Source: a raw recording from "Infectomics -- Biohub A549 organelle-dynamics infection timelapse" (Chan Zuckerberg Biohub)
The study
Live A549 human lung adenocarcinoma cells carrying fluorescent reporters are imaged over time on Mantis, a correlative label-free and light-sheet microscope, in three conditions: uninfected, dengue virus (MOI 5) and Zika virus (MOI 5), with 81 fields each.

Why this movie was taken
It is one of many fields in an organelle-dynamics infection timelapse, not chosen for what it shows, and may be uneventful. This well received dengue virus at MOI 5. Left panel: fluorescence, green = CAAX-mScarlet (plasma membrane), magenta = H2B-IFP (nucleus). Right panel: label-free phase of the same field, one plane. There are 11 frames, 120 min apart, from 5 h to 25 h after infection (taking the archive's 'hours post perturbation' as the first frame); 0.260 µm per pixel. Fluorescence is a projection that may not span the cells' whole depth, shown with gamma 0.7 and fixed contrast; the brightest parts can saturate. Bleaching, drift and focus are not corrected. No channel reports which cells are infected, and fields of one well can overlap, so they are not independent replicates.

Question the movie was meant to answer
How, if at all, do the shape, membrane, nuclei and phase appearance of cells in a dengue-exposed well change between 5 and 25 h, to be compared with uninfected and Zika wells?

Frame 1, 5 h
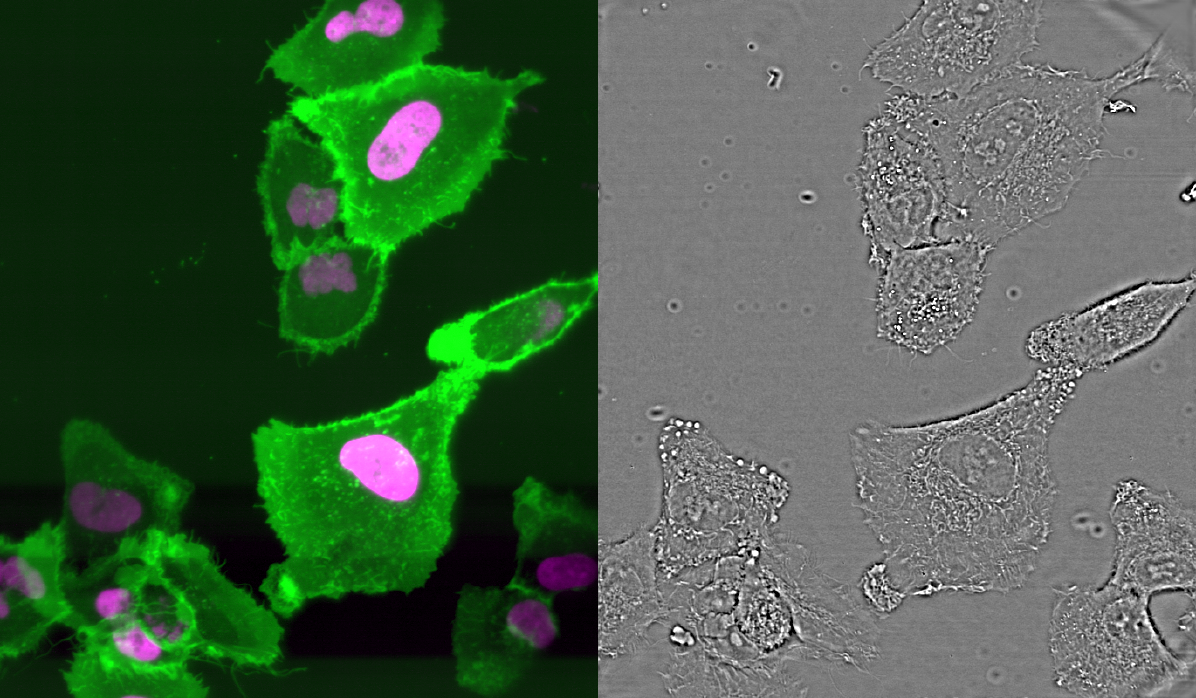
A549 cells are lung adenocarcinoma epithelial cells that spread, crawl and form loose contacts. CAAX-mScarlet is a lipid-anchored protein on the inner face of the plasma membrane, so it reports cell outline, protrusions and some internal membrane. H2B-IFP marks chromatin, and label-free phase adds nucleoli, granules and vesicles.

In other work, dengue virus enters by endocytosis, fuses from acidified endosomes and copies its RNA on remodelled ER membranes, with new virions typically released from about 12 to 24 h. A549 cells can also mount an interferon response. The movie asks whether any of this alters cell shape, membrane or nuclei. Neither marker labels virus or ER, so infection can't be assigned cell by cell.

At 5 h, most cells are adherent and well spread in small islands with open space around them. The large central cell is broad and flat, its margin fringed with short spikes, and its membrane puncta are probably endosomes or small surface folds. It tapers to a membrane-rich contact with an elongated neighbour. Most nuclei are smooth and in interphase, but two dim, adjacent ones are lobed, and the topmost cell's is two-part. Refractile vesicles line one lower cell. In the crowded cluster, a rounder, granular cell with a membrane outline holds dim H2B in several pieces and presses against a neighbour whose nucleus is pinched into two lobes. Without controls, these features can't be attributed to dengue.

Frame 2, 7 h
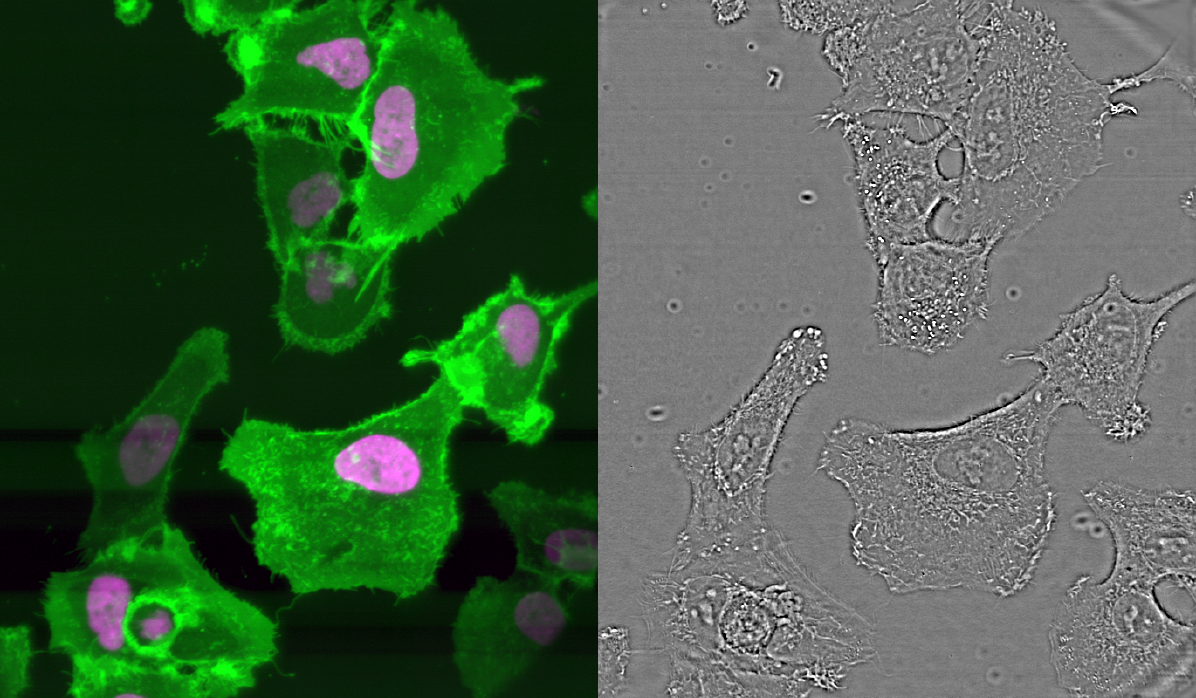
The cells are mainly migrating and rearranging their contacts, with no clear mitosis or new death. In the upper island, the topmost cell has advanced over its neighbours and small gaps have opened between the large cell and the two dimmer ones. Thin membrane strands still span the gaps, probably retraction fibres or filopodia left where adhesions resist the pull. The vesicle-lined cell has stretched into a long lobe with refractile vesicles still at its tip, while the central cell pushes out one side and keeps its contact with the neighbour, which has spread from elongated to polygonal.

The upper dim nucleus has become smoother and more oval, but the lower remains lobed. They could be recently divided sisters, though no division was seen. The topmost nucleus now looks single and tapered, so its two-part form was probably a constriction. In the lower cluster, the rounder granular cell is now a tight membrane ring about 13 µm across, its scattered H2B gathered into one small nucleus, and the pinched nucleus beside it is a single body again. It could be engulfed by, or lying on, its neighbour. None of this is specific to dengue.

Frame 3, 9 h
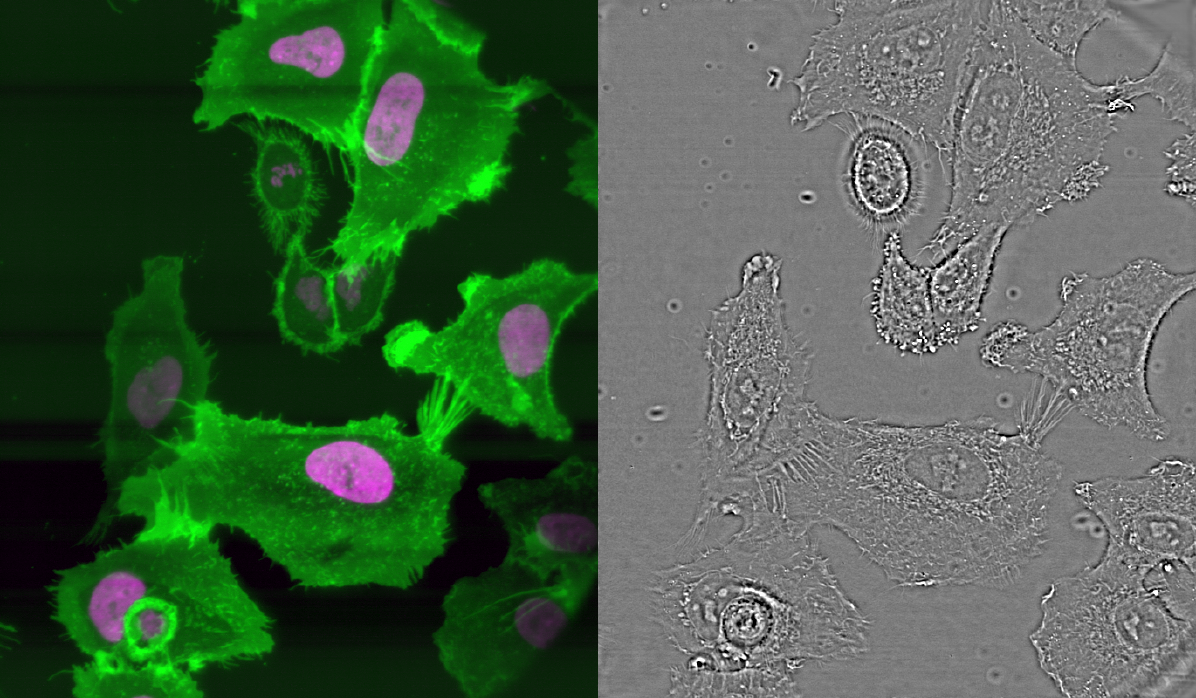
The upper dim cell has pulled in its edges and rounded, keeping a halo of retraction fibres around a smooth, bright-rimmed body. Its H2B is now a few compact clumps, far less signal than at 7 h, so much of its chromatin probably lies outside the projected depth of this taller cell. Mitotic rounding is likely, since actomyosin tension and swelling round a dividing cell while fibres hold its footprint. With no clear metaphase plate, early death remains possible. If it is dividing, it is unlikely to be half of a just-divided pair, as suggested earlier.

Where the lower dim cell lay, two cells now share a straight membrane, each with an irregular nucleus. That cell probably divided and respread between frames, though a hidden second cell or a binucleate cell completing separation can't be excluded.

The central cell has extended toward the elongated cell and lower cluster, meeting them with finger-like protrusions. On the opposite side, its contact has been drawn into a fan of membrane strands, probably still-adherent junction remnants under tension. The ringed small nucleus persists, and the neighbour's nucleus now bends around it. A crescent-shaped host nucleus is typical of cell-in-cell structures in other tumour cultures (PMC5624876), which favours enclosure over lying on top. Nothing here points specifically to dengue.

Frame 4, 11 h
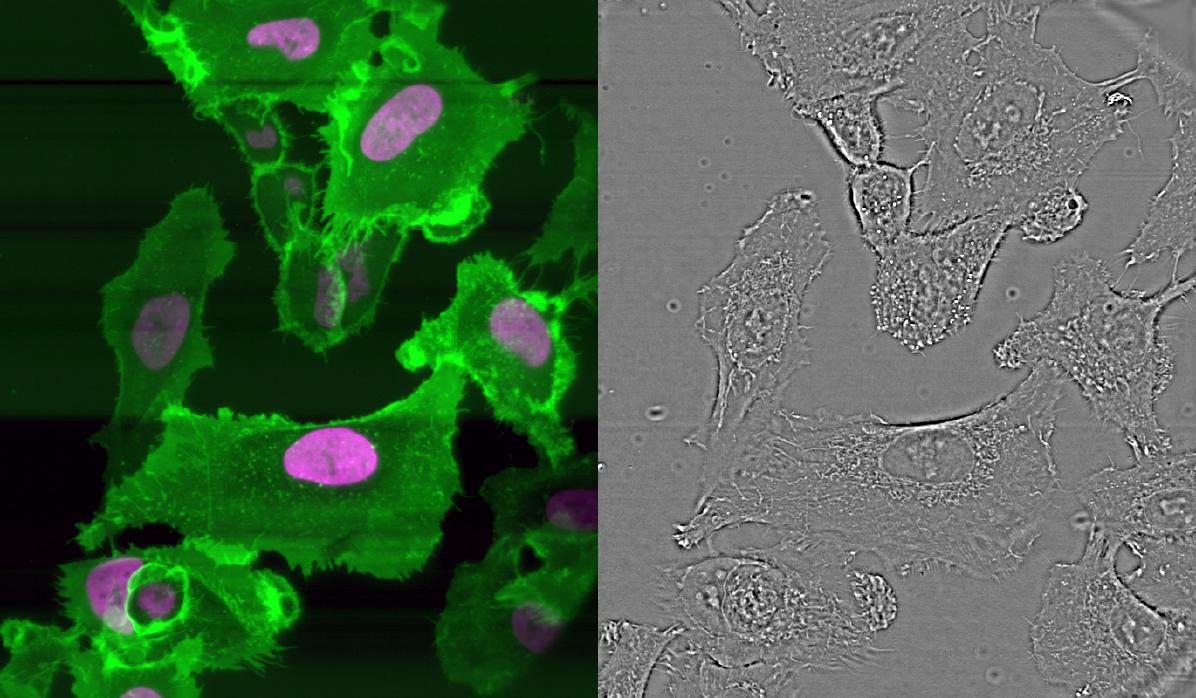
The rounded cell of the upper island has very probably completed mitosis. Two small, touching cells now occupy its place, each with one compact nucleus, which favours division over the early death considered at 9 h. The daughters are already losing their round shape and joining the larger neighbours' borders. In the pair below, the straight shared membrane now lies across one nucleus, so one cell probably overlaps the other.

The central cell has replaced its fan of strands with a broad protrusion reaching the polygonal neighbour. The old fibres may have kept an adhesive track for it to spread along. Its free edge now curves smoothly between anchor points, suggesting contractile actin under tension, though actin is unlabelled.

The ringed body in the lower cluster has widened from about 13 to 16 µm and is less refractile. Its nucleus is intact, rounder and larger, and the neighbour's nucleus is now a deep crescent cupped around it. The enclosed cell may be flattening or swelling, without clear breakdown, and it looks alive inside or tightly against its host. Division and motility continue in this dengue-exposed field, but infection status remains unknown.

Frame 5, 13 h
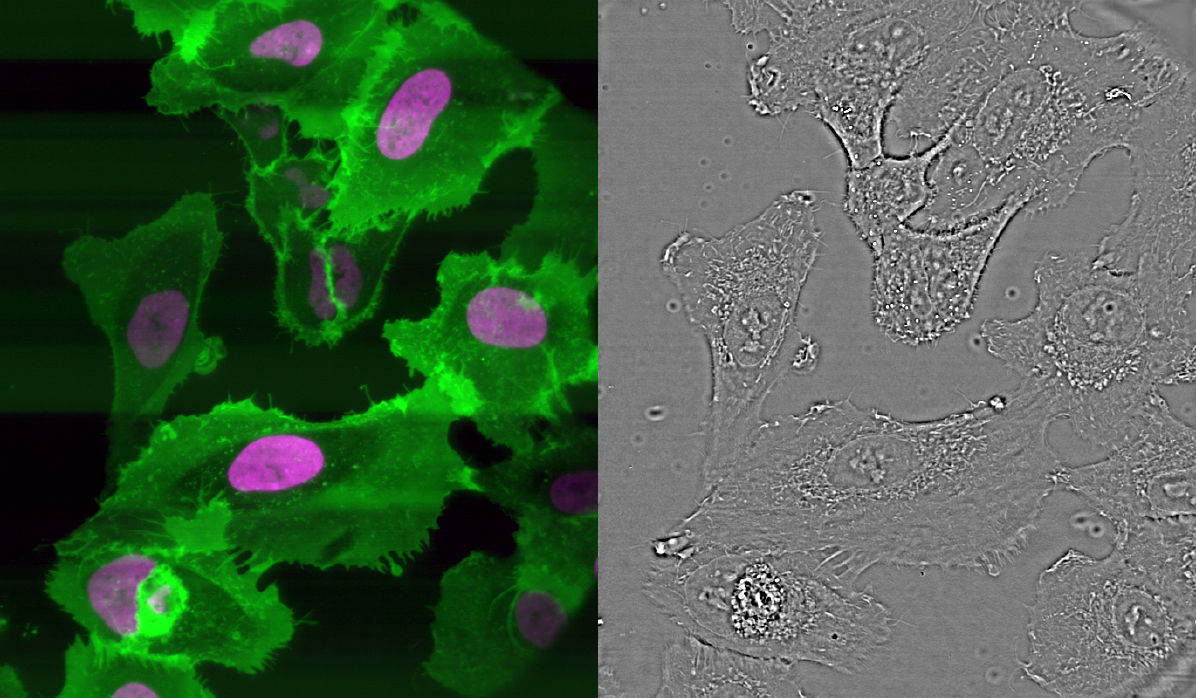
The ringed cell in the lower cluster is now probably dying. Its open membrane outline has collapsed into a dense, wrinkled mass, its H2B area has shrunk, and phase shows strongly refractile granules. Neither earlier possibility, flattening or swelling, fits this shrinkage. The neighbouring nucleus curves around it, consistent with engulfment but not proof of it. Apoptosis or death inside a host cell are both plausible. Dengue can kill cells, but one death here cannot be assigned to it.

The two new daughter cells are flattening and have lost their refractile rims, further supporting division. The lower one now contains two adjoining chromatin bodies, so its nucleus may have re-formed with lobes or after chromosome missegregation. In the pair below, the straight membrane now runs between two elongated nuclei, consistent with a settled cell border and less overlap than at 11 h.

The polygonal cell has spread, with a rounder, broader nuclear profile and a wider contact with the central cell. The large upper cell has drawn in or flattened its ruffled lobe.

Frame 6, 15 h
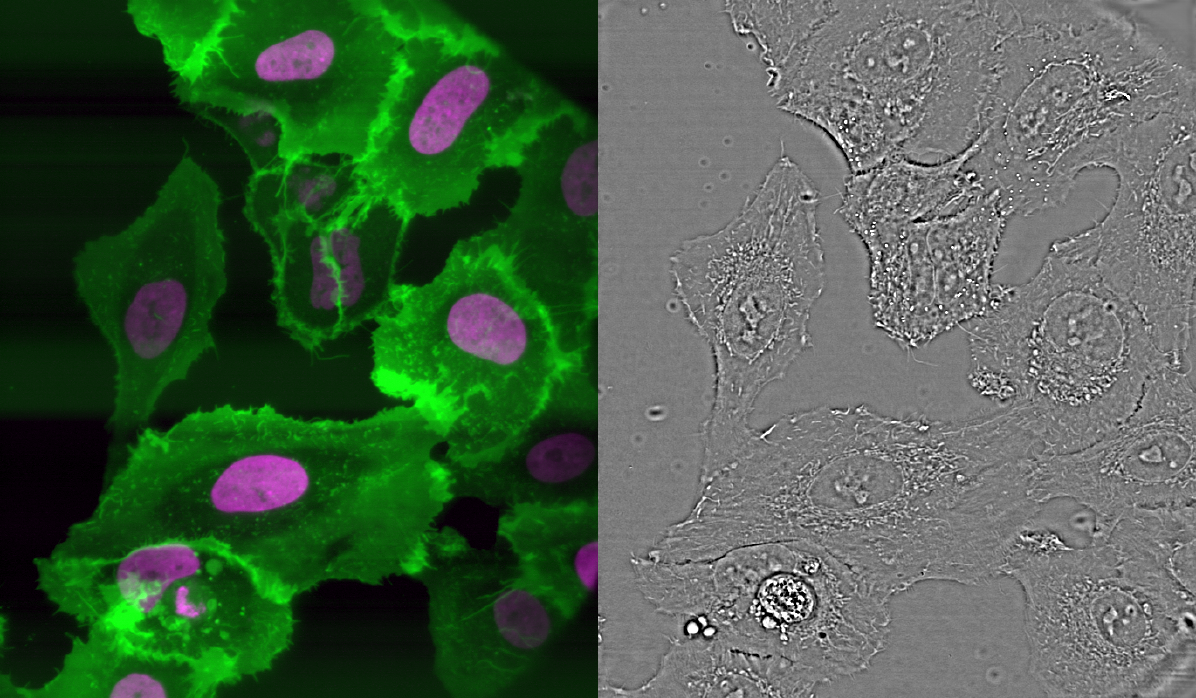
The dying cell in the lower cluster now very probably lies inside its neighbour. Its chromatin has condensed into a small, bright bent piece, and phase shows a smooth, round compartment about 12 µm across, packed with refractile granules. Most of its CAAX-mScarlet coat is gone, while membrane blobs and vesicles are scattered through the surrounding cytoplasm. The neighbour's nucleus is still dented around it, as it has been since 9 h, when the enclosed nucleus looked intact. That order suggests enclosure came before death, with the corpse now probably being digested in a phagosome-like vacuole. Uptake of a cell already committed to die can't be excluded, and whether dengue contributed is unknown.

Elsewhere, the cells keep migrating. The large upper cell has withdrawn from the dim cells, leaving membrane strands, while the topmost cell has advanced toward them. The polygonal cell has spread toward the lower pair, with intense CAAX-mScarlet at its leading edge, probably folded ruffles. The central cell has replaced its spiky lower fringe with a smoother edge, probably as it spread past old adhesion sites. Its nucleus remains intact.

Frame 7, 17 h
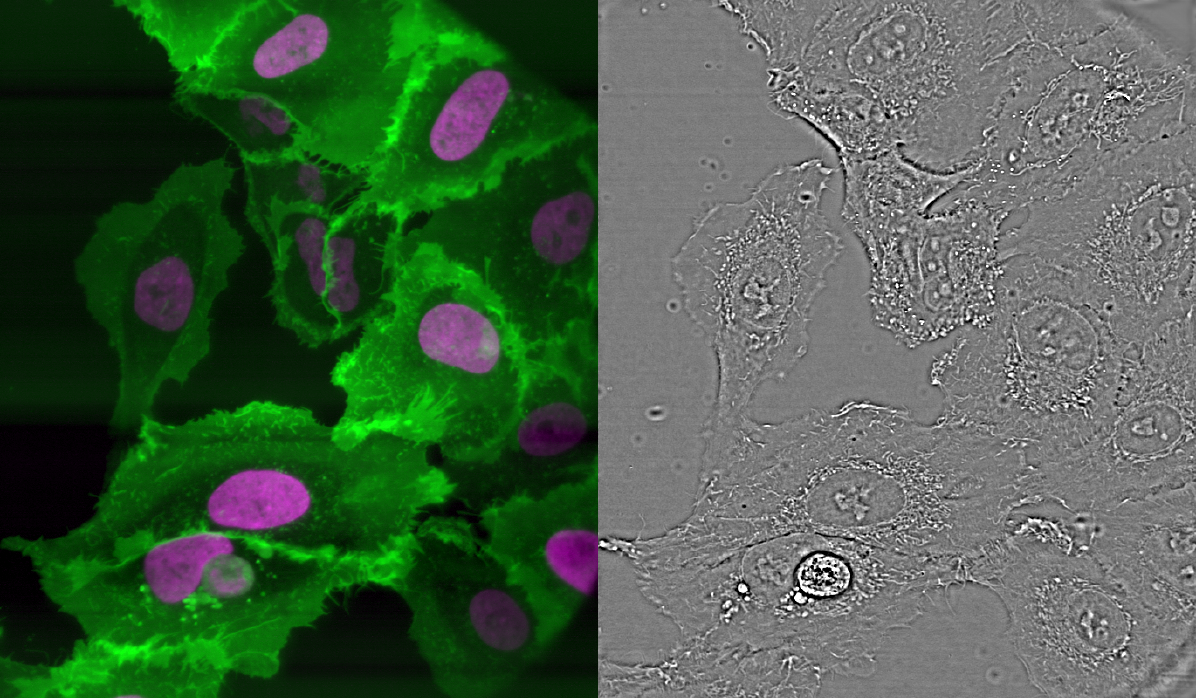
The engulfing cell is probably digesting its dead neighbour. The corpse's compact, bright chromatin has spread into a broader, dimmer H2B signal that fills much of the vacuole but still has a brighter core. The round, granular vacuole remains about 12 µm wide. In other cells, acidified phagosomes degrade corpse DNA and protein, which could explain this, although H2B-IFP might also dim directly in acid. CAAX-mScarlet is now diffuse across the corpse, possibly released from broken membranes, and membrane vesicles cluster beside the host nucleus, perhaps as digestion products. The host looks viable: its nucleus is fuller though still dented, and its margin has extended to contact the cell across the gap.

The polygonal cell has advanced along the central cell, and its intense ruffles have given way to a fan of finger-like membrane at their contact. Its neighbour has spread into the gap below the upper island, making that side more continuous. The lower pair keep their shared border, with their nuclei now more distinct on either side.

No new death or division is evident, and none of this distinguishes dengue from ordinary A549 behaviour.

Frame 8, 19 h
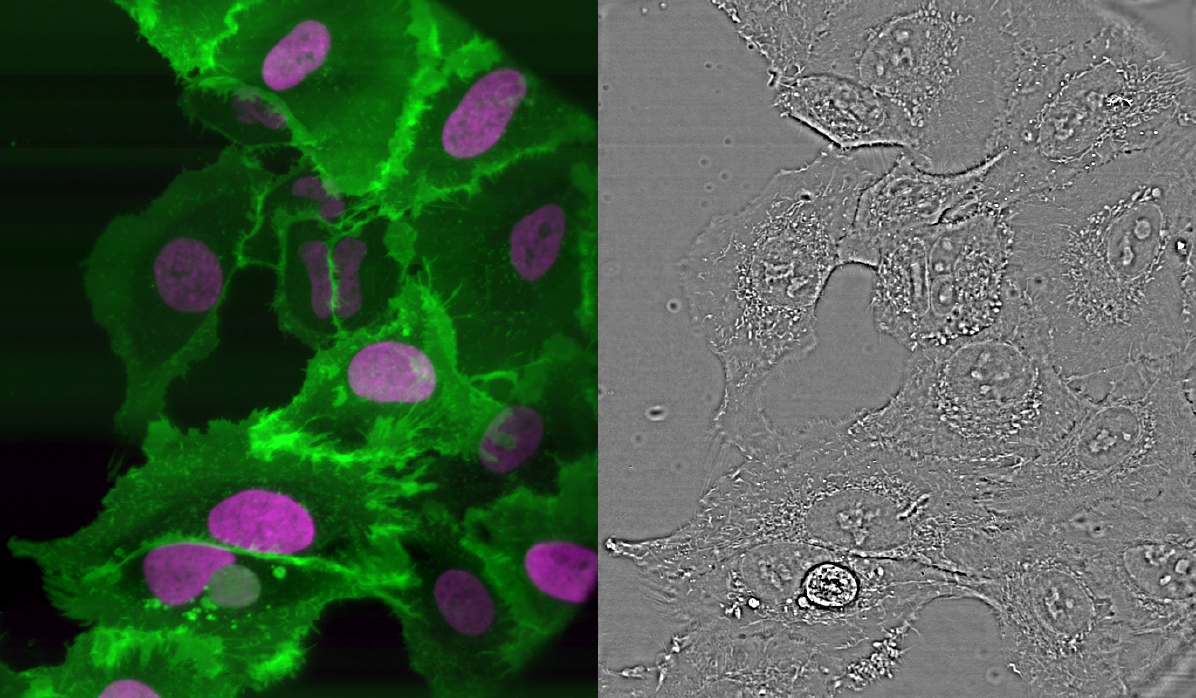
The polygonal cell is migrating along the central cell. Its nucleus and body have moved together toward the open space, while its rear has narrowed into a taper with long membrane strands, consistent with a trailing edge being pulled off its adhesions. The central cell's facing margin, a broad sheet at 17 h, is now cut into finger-like projections, probably local retraction between adhesions. CAAX-mScarlet patches over the dim nucleus behind the polygonal cell could be overlapping membrane or folds in the nuclear envelope.

The formerly isolated cell has reached the upper island, and a smoothly curved, probably tensed edge now bridges the gap. The lower pair's nuclei lie side by side along a straighter shared border, supporting two settled cells.

The corpse's remaining H2B patch has dispersed into a faint, even signal, consistent with continued digestion, yet its vacuole stays round and granular, so clearance is incomplete. The host nucleus remains intact. No dengue-specific change is evident.

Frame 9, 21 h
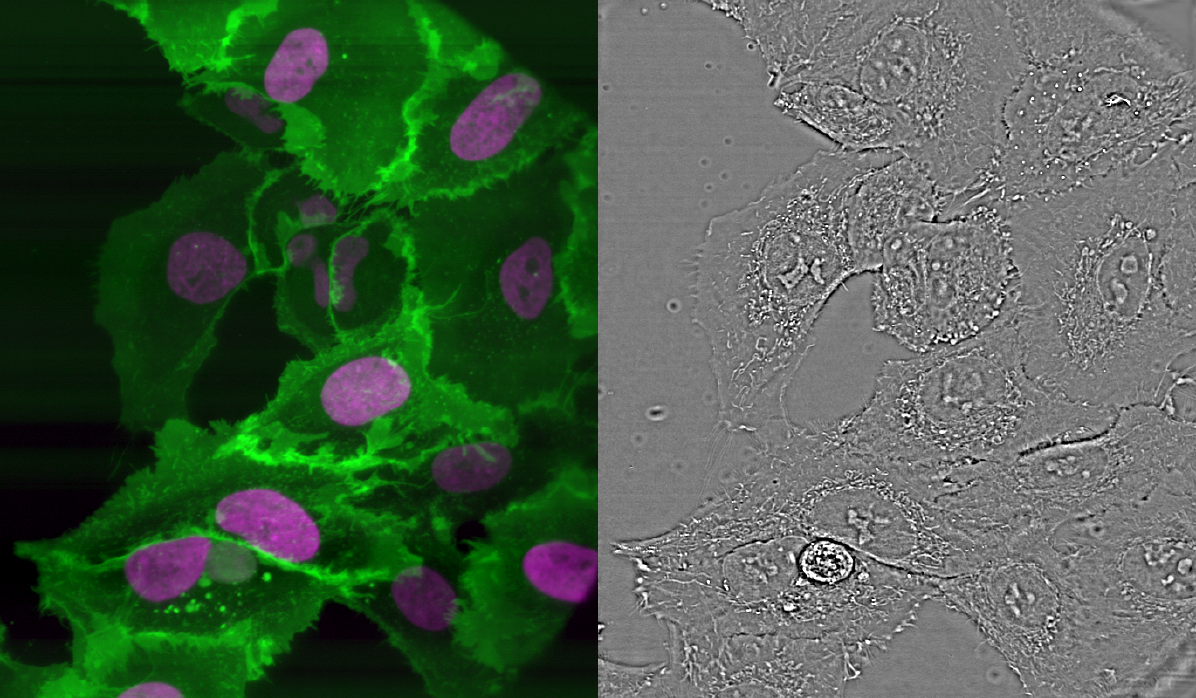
The cells are still crawling and packing together, and the sharpest move is by the dim-nucleus cell behind the polygonal cell. Its nucleus has shifted about 12 µm toward the central cell and stretched along the line of contact, while phase shows a new ridge between it and the polygonal cell, probably a raised or overlapping margin. The CAAX-mScarlet patches over this nucleus have shrunk to thin streaks, which favours overlying membrane over nuclear-envelope folds. The central cell has lost much of its finger-like fringe there.

The formerly isolated cell is moving farther into the upper island, nucleus included, and the topmost cell has spread a lobe over its small neighbour, one of the new daughters. In the lower pair, one nucleus now appears as a rounded piece and a narrow piece: deep lobing, fragmentation or overlap are all possible.

The corpse's H2B is slightly fainter, but its granular vacuole persists. CAAX-mScarlet vesicles lie farther along the host cytoplasm, consistent with continuing breakdown and membrane trafficking. No new death is evident, nor anything specific to dengue.

